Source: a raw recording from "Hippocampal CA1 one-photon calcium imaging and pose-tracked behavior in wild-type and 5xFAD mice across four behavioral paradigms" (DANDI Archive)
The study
A one-photon miniscope collection from dorsal CA1 of freely moving mice in three open-field paradigms and a contextual fear task, made for asking how CA1 cells represent place, movement, objects and context across days, genotypes and treatments.

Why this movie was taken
One of many routine sessions, not chosen for what it shows. A 7-month-old wild-type female explores a 98 cm round arena with black, white and striped floor sectors, a week after a session on a plain floor. GCaMP6s (AAV, CAG promoter) brightens as calcium rises. Left: fluorescence. Right: local dF/F above each pixel's 30th percentile, diffuse background removed, black 0 to white +12.6%; field-wide changes show only on the left. The clip covers 0-59.43 s, starting 399 s into the session; each of 178 frames averages 10 raw frames (about 0.33 s). Pixels 2.53 µm; rigid motion correction; lossy compression leaves blocky texture. Behaviour is not visible; it was scored from a separate video: mostly slow (1-7 cm/s) until about 48 s, then 9-18 cm/s; repeated auto-scored rearing; black sector 2 at 11.0-12.2 and 35.1-45.7 s, striped 48.7-51.5 s, black sector 1 51.5-53.6 s.

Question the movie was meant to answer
Which spots in the field change brightness, when, and does any change accompany movement, rearing or position on the floor?

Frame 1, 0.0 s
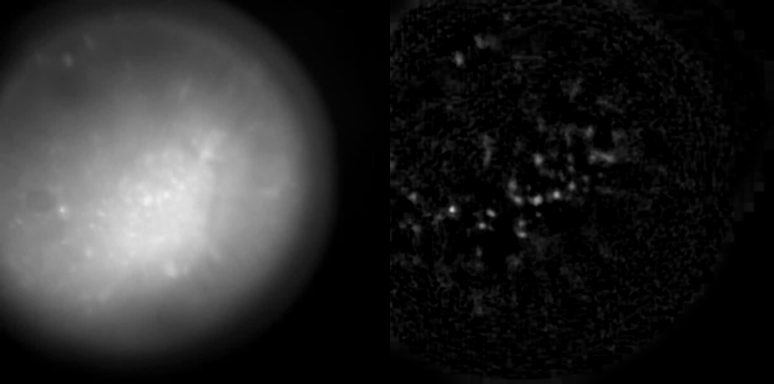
Dorsal CA1 is a thin, tightly packed sheet of pyramidal cells, intermingled with interneurons. In other work, many pyramidal cells fire bursts when the animal crosses a particular place, and their activity also varies with speed and behavioural state. Each burst opens voltage-gated calcium channels, and GCaMP6s brightens within a few hundred milliseconds and then fades over a second or more, so a cell stays lit after its spikes end. The CAG promoter does not restrict expression to pyramidal cells, so a spot's cell type is not certain. The recording tests whether individual cells' transients accompany movement, rearing or floor sector in a wild-type mouse.

At the start, with the mouse moving slowly in the centre of the arena during an auto-scored rearing bout, a sparse subset of cells has calcium above its own baseline. A dozen or so compact, soma-sized spots stand out in dF/F, mostly in a belt across the brightly labelled centre. The strongest is a small spot off to the belt's side that is also very bright in raw fluorescence, so it may be a firing cell or a constantly bright source. The broad glow in raw fluorescence is probably pooled out-of-focus signal from labelled somata and neuropil, so it does not show that all those cells are active. Fainter elongated patches could be processes, neuropil or vessel-edge motion. One frame cannot separate rising from decaying transients, nor reveal any spatial tuning.

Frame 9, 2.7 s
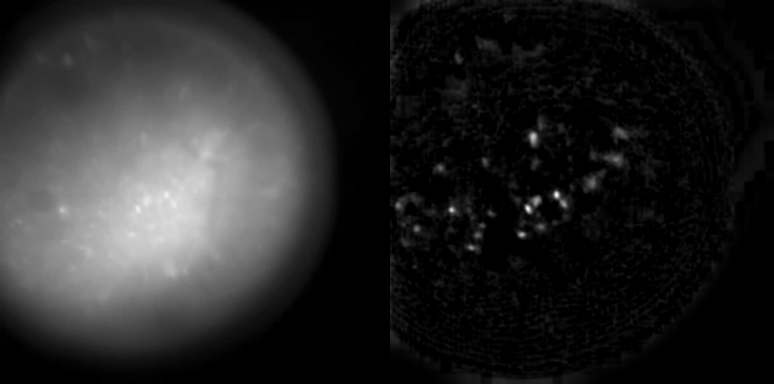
CA1 cells are turning over one at a time rather than firing as a block. A cell above the central belt lights up between 0.3 and 1.0 s, peaks around 1.3-1.7 s and is already dimming at 2.7 s. A belt cell below it brightens over the same early period and then fades. Another belt cell switches on near 1.3 s and stays bright, and by 2.4 s a pair further along the belt has strengthened. Fast rises and slower falls fit short spike bursts loading GCaMP6s with calcium that the cell then clears.

The raw glow is not steady: it gains about 3% to 0.7 s and then drops about 8% by 2.7 s, across the whole field. The later belt cells rise while it falls, so they are not simply following it. That shared swing could be pooled neuropil activity, blood flow or a small optical change.

The small spot off to the side shows neither a rise nor a decay, which fits a constantly bright cell or other source better than repeated bursts. An elongated patch beyond the belt swells and fades more diffusely, probably out-of-focus cells or neuropil. All this falls within one auto-scored rearing bout at low speed, so the bout by itself does not set these separate onsets.

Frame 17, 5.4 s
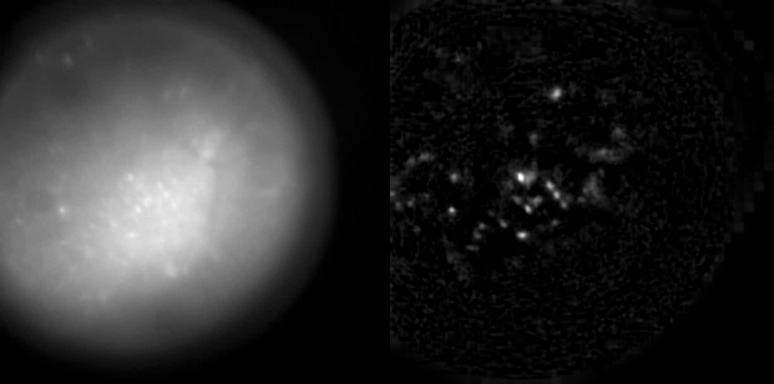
A new CA1 cell has become the most active in the field, while cells that fired earlier clear their calcium. This cell, at the upper edge of the central belt, is faint at 3.0 s, clear at 3.7 s and strong by 4.0-4.4 s, when it also stands out in raw fluorescence. A climb over about a second suggests several spikes summing in GCaMP6s rather than one. It remains bright at 5.4 s, with a fainter glow beside it that may be a neighbour.

A second cell, well above the belt, starts weakly around 4.0-4.4 s and is strong by 5.4 s. The cell that peaked near 1.5 s fades through this time but is still faintly visible, so its calcium signal outlasts its main burst by seconds. A lower belt cell dims by 3.7 s and rebrightens at 5.4 s, probably from renewed firing. The small side spot keeps the same brightness, again without a transient.

These handovers occur within mostly slow movement, outside the scored sector visits and inside one long auto-scored rearing bout. Speed, floor pattern or the bout alone therefore does not readily explain them; small changes of place or posture, or internal dynamics, could still contribute.

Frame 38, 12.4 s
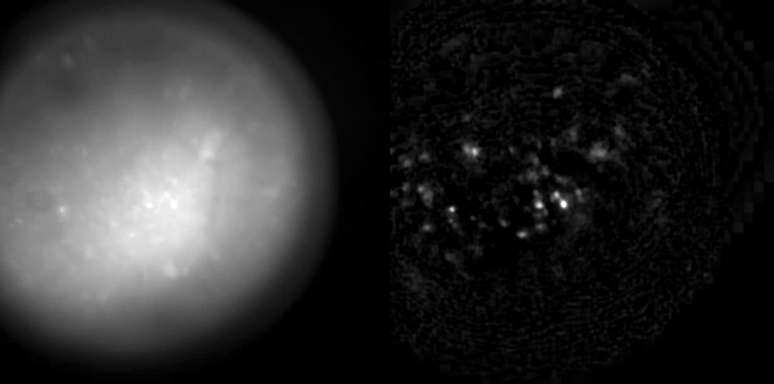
Activity in CA1 passes to another cell, at the far end of the central belt, which probably keeps firing while its neighbours turn over. It is weak at 5.4 s, bright by 6.0-6.7 s, strongest in raw fluorescence near 8 s and still lit at 12.4 s. More than six seconds is long for GCaMP6s to decay after one short burst, so repeated spiking is likelier.

Meanwhile the earlier leader at the belt's upper edge has largely faded by 8.7 s. Two cells above the belt light up between 6.7 and 7.7 s, then fade by 10.1 s, matching briefer bursts. The high cell dims by 8.7-10.1 s and partly rebrightens at 11.4 s, probably firing again.

The sustained belt cell rises four to five seconds before black sector 2 is entered at 11.0 s, so that floor cannot have triggered it. Of a close pair of spots above the side spot, one member comes on at 11.1-11.4 s, just as the sector is entered, and the other strengthens at 12.1-12.4 s, around the exit. The second member, however, had already flared at 9.1-9.7 s, before the visit, so the pair does not need that floor to fire. An auto-scored rearing bout ends at 11.5 s and could also matter.

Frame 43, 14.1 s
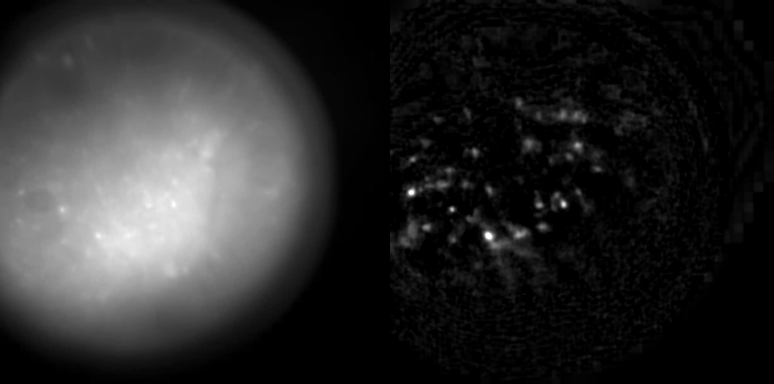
CA1 shifts from one-by-one turnover to a more clustered recruitment. Cells or neuropil above the belt brighten by 13.1-13.4 s, and a row farther above follows by 13.8 s. A lower-belt cell then climbs from near baseline at 13.1 s to the brightest in the field at 14.1 s, as another cell beyond the side spot switches on. Both also appear in raw fluorescence, so these fast rises probably reflect strong spike bursts.

Streaks fan out from the lower cell in step with its rise, suggesting active processes, scattered light from a bright soma or out-of-focus neighbours. The field-wide raw glow gains only about 2% at 13.8 s and then falls, and the small side spot stays equally sharp, which argues against a focus change. Shared input or a network burst could align these cells, but with so many cells turning over chance could too. An auto-scored rearing bout begins at 13.6 s: the first rises precede it, while the strongest follow its start.

The sustained belt cell slowly dims, and the pair above the side spot fades from about 13.1 s. That follows the exit from black sector 2 at 12.2 s, but ordinary calcium clearance would look the same.

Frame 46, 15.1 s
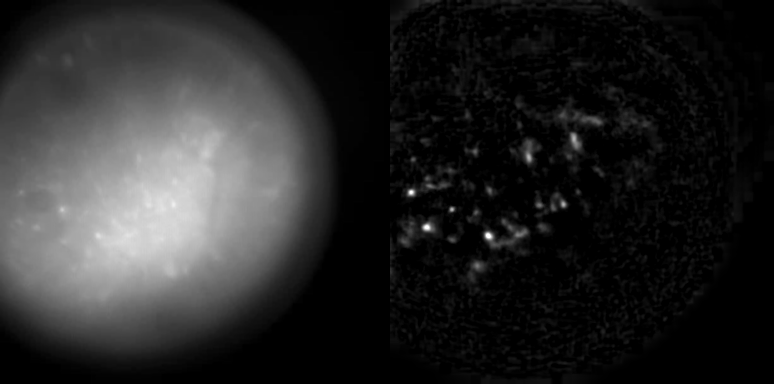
CA1 comes out of the clustered recruitment with new cells joining in sequence. A cell away from the belt, near the side spot, had already lit moderately at 12.4-13.1 s; it climbs again from 14.8 s and is among the brightest by 15.1 s, when it also shows in raw fluorescence. This second steep rise probably reflects a fresh, stronger spike burst. Two compact spots above the belt sharpen over the same time beside cells already lit, so they look like neighbours starting to fire, and a blurred patch below the belt grows from 14.4 s, probably a deeper cell.

The lower-belt cell stays bright, as expected from slow GCaMP6s decay or continued firing. Its streaks lose roughly half their signal within about a second while the raw glow falls by 5% across the field. Sharp landmarks keep their width, so a focus shift is not needed; calcium clearing from thin processes or from out-of-focus neighbours fits the streaks' fade. The far row also fades unevenly.

These onsets come 2-3 s after black sector 2 was left and more than a second into an auto-scored rearing bout, so neither arrival on that floor nor the start of the bout directly explains them.

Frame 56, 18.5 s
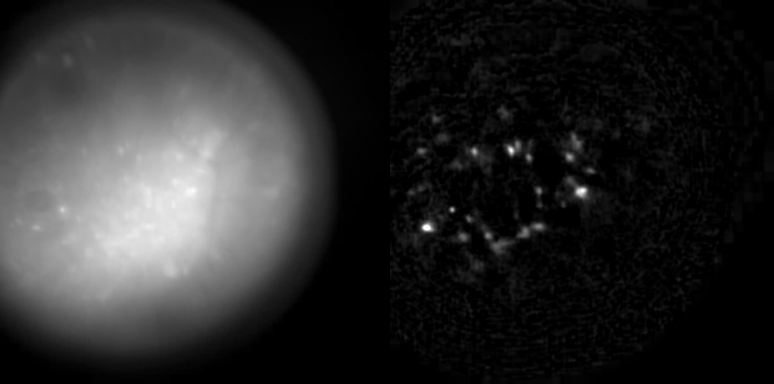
CA1 first clears calcium from its last cluster, then recruits a partly different set of cells almost together. The bright lower-belt cell fades steadily from 15.8 to 17.5 s, a pace that suits GCaMP6s decay after its burst ended. The blurred patch below it is brightest around 15.1-15.8 s and also wanes. Two other cells, one high above the belt and one beyond its upper edge, light up by 16.1 s and then dim, so brief single-cell bursts continue during the lull.

Between 17.8 and 18.5 s, a cell at the belt's upper edge jumps to among the brightest in the field and stands out in raw fluorescence. Over the same step, an already lit cell far to the side rebrightens, and spots above the belt strengthen, one group already faintly visible at 17.8 s. Shared input or a network burst could align them, though with this rate of turnover so could chance. The raw glow rises about 5% over the same second, but the small steady side spot hardly changes, which weakens a purely optical cause.

The mouse is outside the scored sectors and already four seconds into an auto-scored rearing bout, so neither those floors nor the start of rearing is the immediate trigger.

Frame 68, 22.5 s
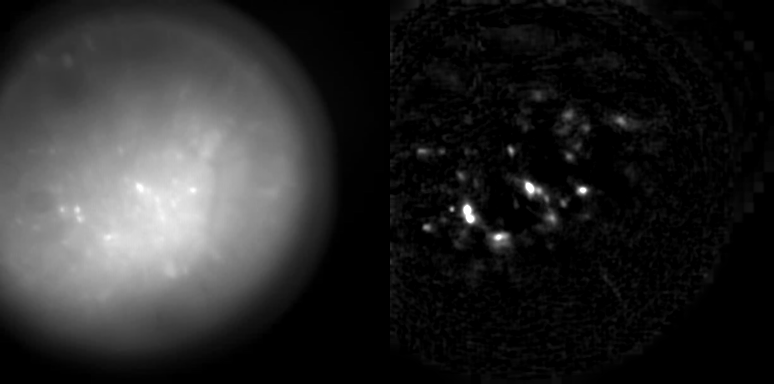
CA1 goes from the fading near-synchronous group to a new, stronger set that starts almost together. The far side cell dims slowly over about four seconds, consistent with calcium clearance. The upper-edge belt cell sags only slightly by 21.2 s and then rebrightens, so it fires again rather than simply clearing. Most spots above the belt fade by 20.5 s.

A short row of belt cells emerges by 19.8-20.5 s, and the lower member of a touching pair near the side spot climbs from 19.8 s to strong by 20.8-21.2 s. Then, between 20.8 and 21.5 s, its touching partner, the cell at the inner end of the belt row, a spot above the belt and one beyond the upper edge all start within the same frames, as the upper-edge cell turns up again. A lower-belt cell sharpens from a diffuse patch by 22.5 s. The strongest of these stand out in raw fluorescence.

The joint step coincides with arrival at the wall at 21.1 s and the start of an auto-scored rearing bout at 21.0 s, outside the scored sectors. Posture, a wall position or shared network input could drive it, but one coincidence among many onsets could be chance. The raw glow rises only about 3%, and the side spot does not sharpen, so it is not a focus change.

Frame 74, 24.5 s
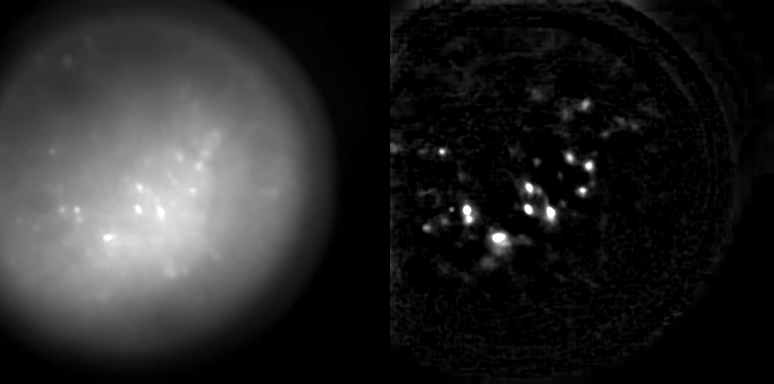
CA1 keeps extending the active set, so more cells are active together because new bursts begin before earlier calcium has cleared. A cell well off the belt, above the side spot, and one inside the belt both appear by 22.8 s. The belt cell climbs to strong by 23.2-23.5 s. Between 23.5 and 23.8 s, its neighbour changes from a diffuse patch to a compact bright soma, while two cells above the belt also brighten. The belt neighbour keeps strengthening to 24.5 s, which favours continued spiking over a momentary focus change.

The lower-belt cell grows too, probably from repeated bursts, and the haze beneath it may be out-of-focus neuropil or deeper cells. Meanwhile the earlier inner-belt cell dims. In the touching pair, the lower member, which rose first, fades ahead of its partner, supporting two separate cells.

This build-up occurs while the mouse moves slowly by the wall, outside the scored sectors and inside one auto-scored rearing bout that began at 21.0 s. Neither fast running nor those floors is required. Wall position or an upright posture could favour this set, although a single bout cannot separate the two, and onsets spread over seconds do not mark its start.

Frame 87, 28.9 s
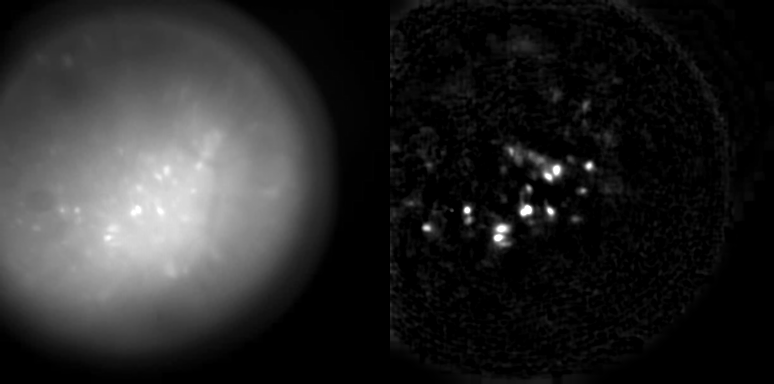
CA1 keeps the active group going by recruiting cells directly beside those already lit, while the earlier burst cells clear their calcium. An inner-belt soma gains a touching neighbour by 25.9 s, and the two nearly merge by 26.9 s. The lower-belt cell gains a separate one just above it by 26.9 s, strong by 27.5 s. Toward the belt's upper edge, one cell lights up by 25.9 s. Its neighbour emerges by 27.5-27.9 s and outshines it by 28.9 s as the first dims. These separate onsets suggest different cells bursting in turn, perhaps sharing input, though dense packing and light spilling between neighbours could mimic some of this.

A band beside that upper pair spreads from 27.5 s, more likely neuropil, processes or deeper cells than one soma. Over the same second, a spot above the belt and the far side cell, both active earlier, brighten again. Meanwhile the cell above the side spot is almost gone by 27.5 s, and several belt cells fade over seconds, as expected when GCaMP6s outlasts spiking. The haze below the lower-belt cell has also cleared.

The mouse is slow and outside the scored sectors, and auto-scored rearing runs until 28.8 s. It leaves the wall at 27.6 s, about when the upper neighbour, the band and the re-firing cells appear, so a changing position is a candidate cause, from one occasion only.

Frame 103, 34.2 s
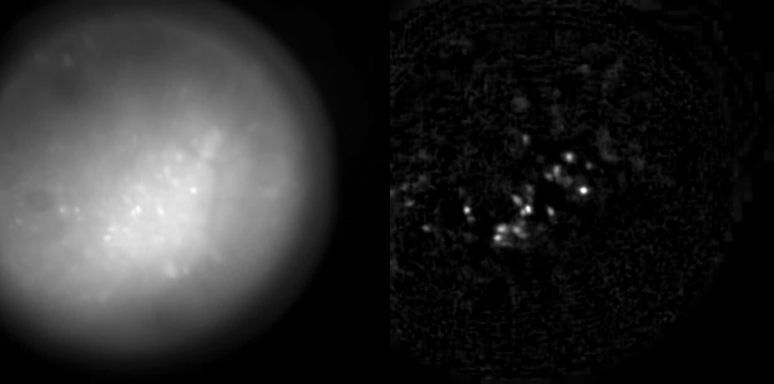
CA1 winds down the large active group while replacing only a few of its members. The touching upper-edge pair, the inner-belt pair and the lower-belt pair all dim gradually from about 29-30 s to 34.2 s. This slow loss suits spiking that stops or thins out while the cells clear their calcium. The band beside the upper pair goes faster, mostly gone by 32.6 s, as spread-out neuropil or deeper cells lose their shared drive.

One belt cell runs against the trend: the upper-edge cell that led at 18.5 s. It has dimmed to about half by 28.9 s, rebrightens sharply at 29.9 s, is strongest at 32-33 s and, although then fading slightly, is the brightest cell by 34.2 s because the others have waned. Separate bursts of the same cell are likely. A cell above it jumps up between 31.6 and 32.6 s, then fades, like a briefer burst. A third joins beside the lower-belt pair at 33.2 s, just after the mouse reaches the wall at 33.0 s. These sharp newcomers, and a side spot that stays sharp, argue against defocus as the main cause of the decline.

All this precedes the black sector 2 entry at 35.1 s, so cells already lit cannot be attributed to that floor. The cell above and the third cell both rise between auto-scored rearing bouts, so rearing is not needed for them.

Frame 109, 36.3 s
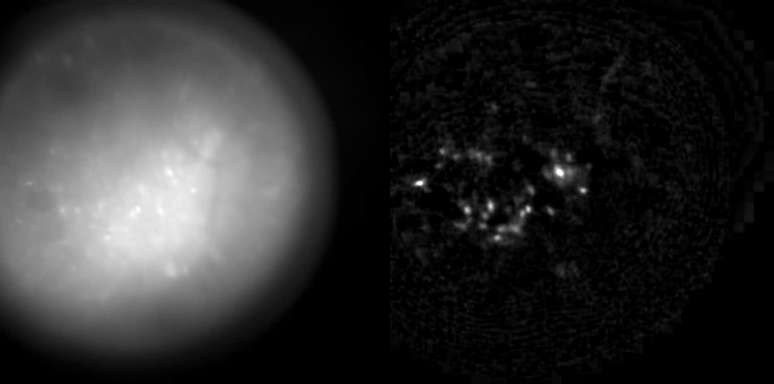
CA1 switches from winding down to recruiting a new, spatially scattered group of cells within about a second. At the belt's upper edge, a soma at or right beside the fading upper-edge pair climbs from a weak patch at 34.6 s to among the brightest in the field by 35.3 s and stays there. A cell far to the side, off the belt, appears at 34.9 s and is sharp by 35.3 s. Both stand out in raw fluorescence, so strong bursts are likely. The off-belt cell that fired at 22.8 s lights again at 34.9-35.3 s, more weakly. A small cluster in the lower belt resolves into several spots from 34.9 to 35.6 s, and a fainter row above the belt joins by 35.9-36.3 s. Meanwhile the far belt leader and the lower-belt pair dim, so this is turnover rather than a general brightening.

The first rises begin just before the 35.1 s entry into black sector 2, and GCaMP6s lags spiking, so arrival on that floor cannot have started them. Auto-scored rearing begins at 33.7 s and the mouse leaves the wall at 34.4 s, so a changing position, approach to the border, posture or shared network input could explain the timing; the later row could still relate to the floor. A haze growing around the upper-edge soma is probably neuropil or out-of-focus neighbours. The field-wide raw glow is also climbing, by about 5% since 33.6 s, as movement picks up.

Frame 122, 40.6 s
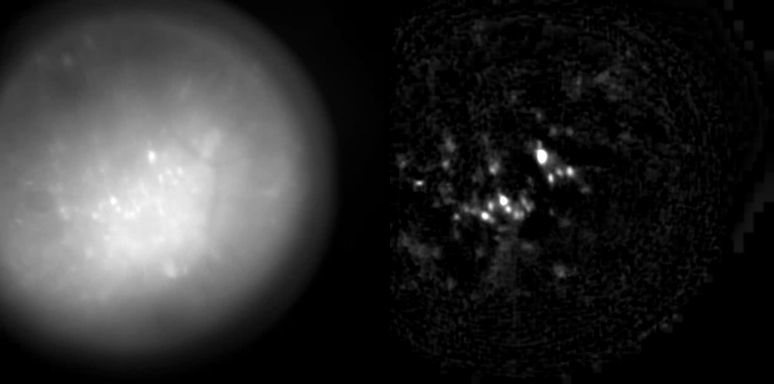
CA1 follows the entry into black sector 2 with more turnover, as cells at the belt's upper edge burst in succession. The soma that led at 36.3 s gains a touching neighbour by 36.9 s, which soon outshines it. A cell just above them grows from a weak patch at 37.6 s to the brightest in the field by 38.3-39.3 s, while a fourth appears below it by 38.3 s, at nearly the same place as a cell that burst at 25.9 s on another floor. The new leader also stands out in raw fluorescence, so a strong or sustained spike burst is likely; the glow fanning from it may mix its processes, neuropil and scattered light.

Two lower-belt cells then surge between 39.3 and 40.6 s. Meanwhile the row above the belt is largely gone by 37.6 s. The far side cell sinks by 38.6 s, fires again at 39.3 s and then fades. The raw glow rises about 4% across the field at 38.9-40.0 s, and the steady side spot has begun to look slightly broader, an early sign that the focal plane is drifting.

The mouse stays on the same floor throughout, and auto-scored rearing ends at 39.1 s, so these staggered onsets need something more than floor pattern, perhaps position within the sector or internal sequences. No strong pair like that of the first visit is evident off the belt, weakening the suggested link to this floor.

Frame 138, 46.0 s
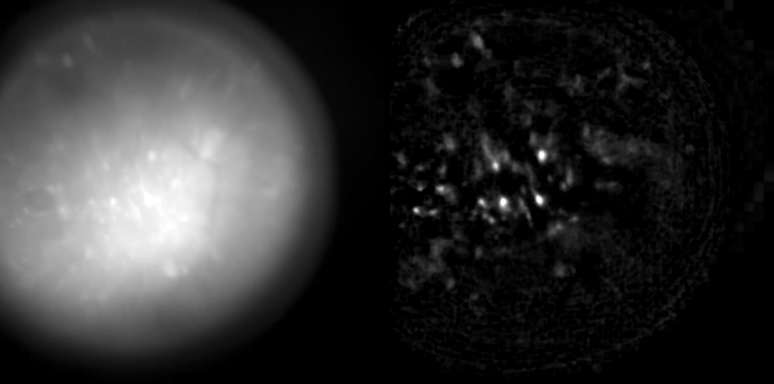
CA1 lets the upper-edge and lower-belt bursts subside, then recruits a scattered group with a more diffuse signal. The upper-edge leader shrinks gradually from about 42 s, and its lower neighbours and most of the lower-belt cluster fade over several seconds, as expected when spiking thins and GCaMP6s decays. A cell touching the leader brightens from 42.3 to 43.3 s and then dims, a briefer burst; it is the cell above the belt that fired at 1.3-1.7 s, outside this sector. One lower-belt soma stays bright, probably still firing.

A cell toward the side is clear by 44.3 s, and a belt cell goes from faint to strong by 45.0 s. Another, just above the belt, sharpens by 46.0 s. Parallel streaks and diffuse patches appear, and the raw glow jumps almost 5% across the field in one step at 46.0 s. Over the preceding seconds the steady side spot has widened from about 18 to 22 µm, so the focal plane has moved and the streaks may be processes or cells at another depth as much as newly active neuropil.

The first new rises precede the exit from black sector 2 at 45.7 s, the auto-scored rearing from 45.6 s and the faster running after 48 s, so none of these started them. The glow jump does coincide with rearing and arrival at the wall at 45.9 s.

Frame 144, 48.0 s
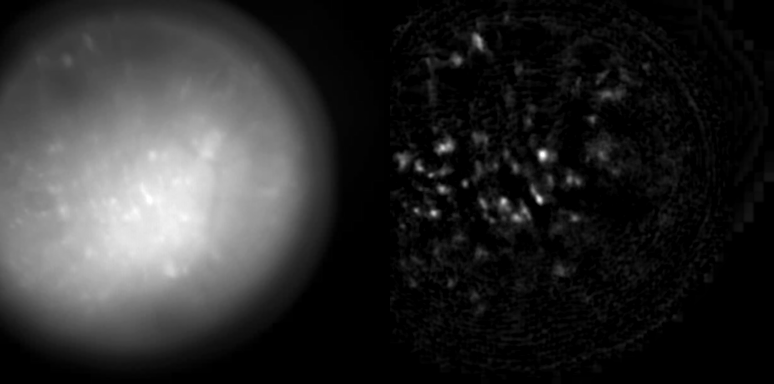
CA1 moves its activity from the belt to a local group of cells off to its side, while several belt bursts wind down. One soma in this group sharpens by 46.7 s. A touching clump above it builds from a faint patch to bright by 47.3 s, at the place of the off-belt cell that fired at 22.8 and 35.3 s, and several smaller neighbours join between 47.0 and 47.3 s. A fainter pair at the opposite end of the belt appears by 47.0 s, and most of these stay lit at 48.0 s, so brief flicker is unlikely.

The cell that sharpened at 46.0 s and its streaks mostly fade by 47.0 s, and a lower-belt soma dims steadily, as expected when GCaMP6s outlasts spiking. The soma just above the belt stays bright, probably still firing. The raw glow peaks at 46.3 s and loses about 7% by 48.0 s while the diffuse patch beyond the belt recedes. Because the side spot has also blurred, focus contributes to what is seen here, but cells that brighten while the glow falls are probably firing.

The new group rises about a second after leaving black sector 2, as the mouse is auto-scored rearing (45.6-47.2 s) at the wall (45.9-47.1 s), and before the faster running. Wall position or posture could drive it, as could internal activity, but the earlier wall bouts did not light this group as a whole.

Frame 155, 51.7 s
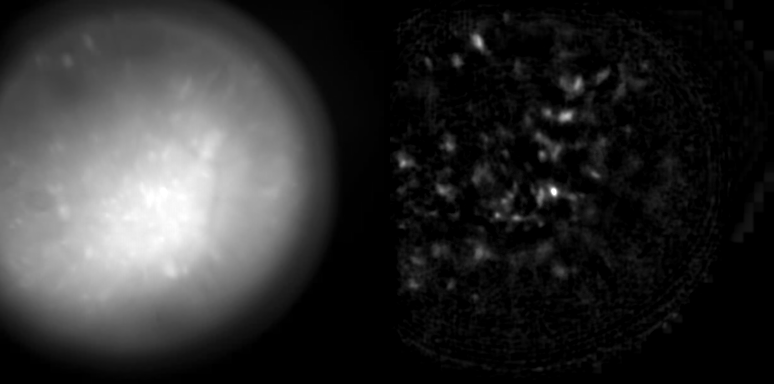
CA1 changes its active set as the mouse speeds up, with no uniform surge across labelled cells. The side group loses calcium from about 49.4 s and is mostly dim by 51.0 s, though one elongated member peaks at 48.7-49.7 s, perhaps adjoining cells or a process. The soma just above the belt fades too, while a lower-belt cell flares near 48.7-49.4 s before declining.

A belt cell that is inconspicuous at 50.4 s becomes the brightest by 51.0 s and stays so, probably after a strong burst. Cells above the belt join from 50.4 s, with one pair sharpening by 51.7 s.

These later onsets come during the fastest running and the striped-floor crossing, before black sector 1 at 51.5 s, so that sector did not start them. Auto-scored rearing ends at 49.3 s and resumes only at 51.5 s, so it did not start the belt burst. Speed, stripes and changing position coincide here and cannot be separated. The raw glow gains about 4% between 51.0 and 51.7 s across the field. The steady side spot is now about half again as wide as in the first half-minute, so the focal plane has shifted and part of the changed, blurrier pattern is optical; pooled neuropil activity or blood flow may add to it.

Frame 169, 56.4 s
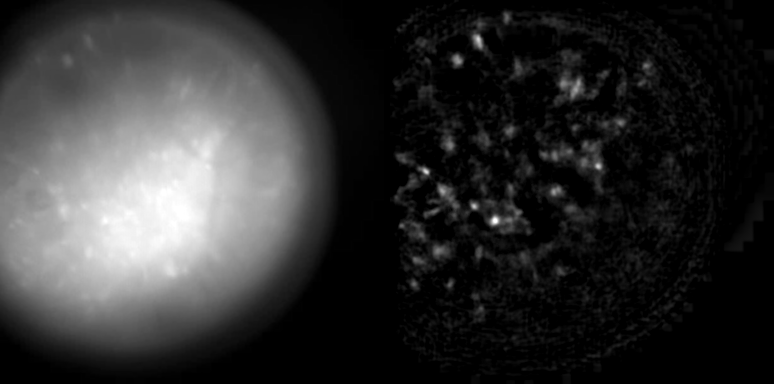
CA1 keeps passing activity between cells during faster running, with strong bursts still confined to a few cells at a time. The belt leader at 51.7 s dims through 55.7 s, and the bright pair above the belt is mostly gone by 53.4 s, as expected when calcium clears after spiking. A cell farther above the belt does the opposite, building slowly to a peak near 53.7 s and fading only later, probably from sustained firing. A central belt cell, perhaps with a touching neighbour, surges between 52.4 and 53.4 s and fades by 55.7 s, a briefer burst. An upper-edge cell emerges at 54.1 s and stays bright to 55.7 s, when a cell toward the side also stands out. Two compact lower-belt somata then switch on between 55.7 and 56.4 s; the stronger also shows in raw fluorescence, favouring a fresh burst.

The central cell rises inside black sector 1, but one crossing cannot show floor tuning; the later onsets follow the 53.6 s exit, along the wall from 54.2 s and without scored rearing. Changing position during running could drive this sequence, as could internal dynamics. The raw glow swells by about 5% across the field near 53.4 and 56.7 s, so the diffuse patches that come and go around the somata may be neuropil, blood flow or small optical changes.

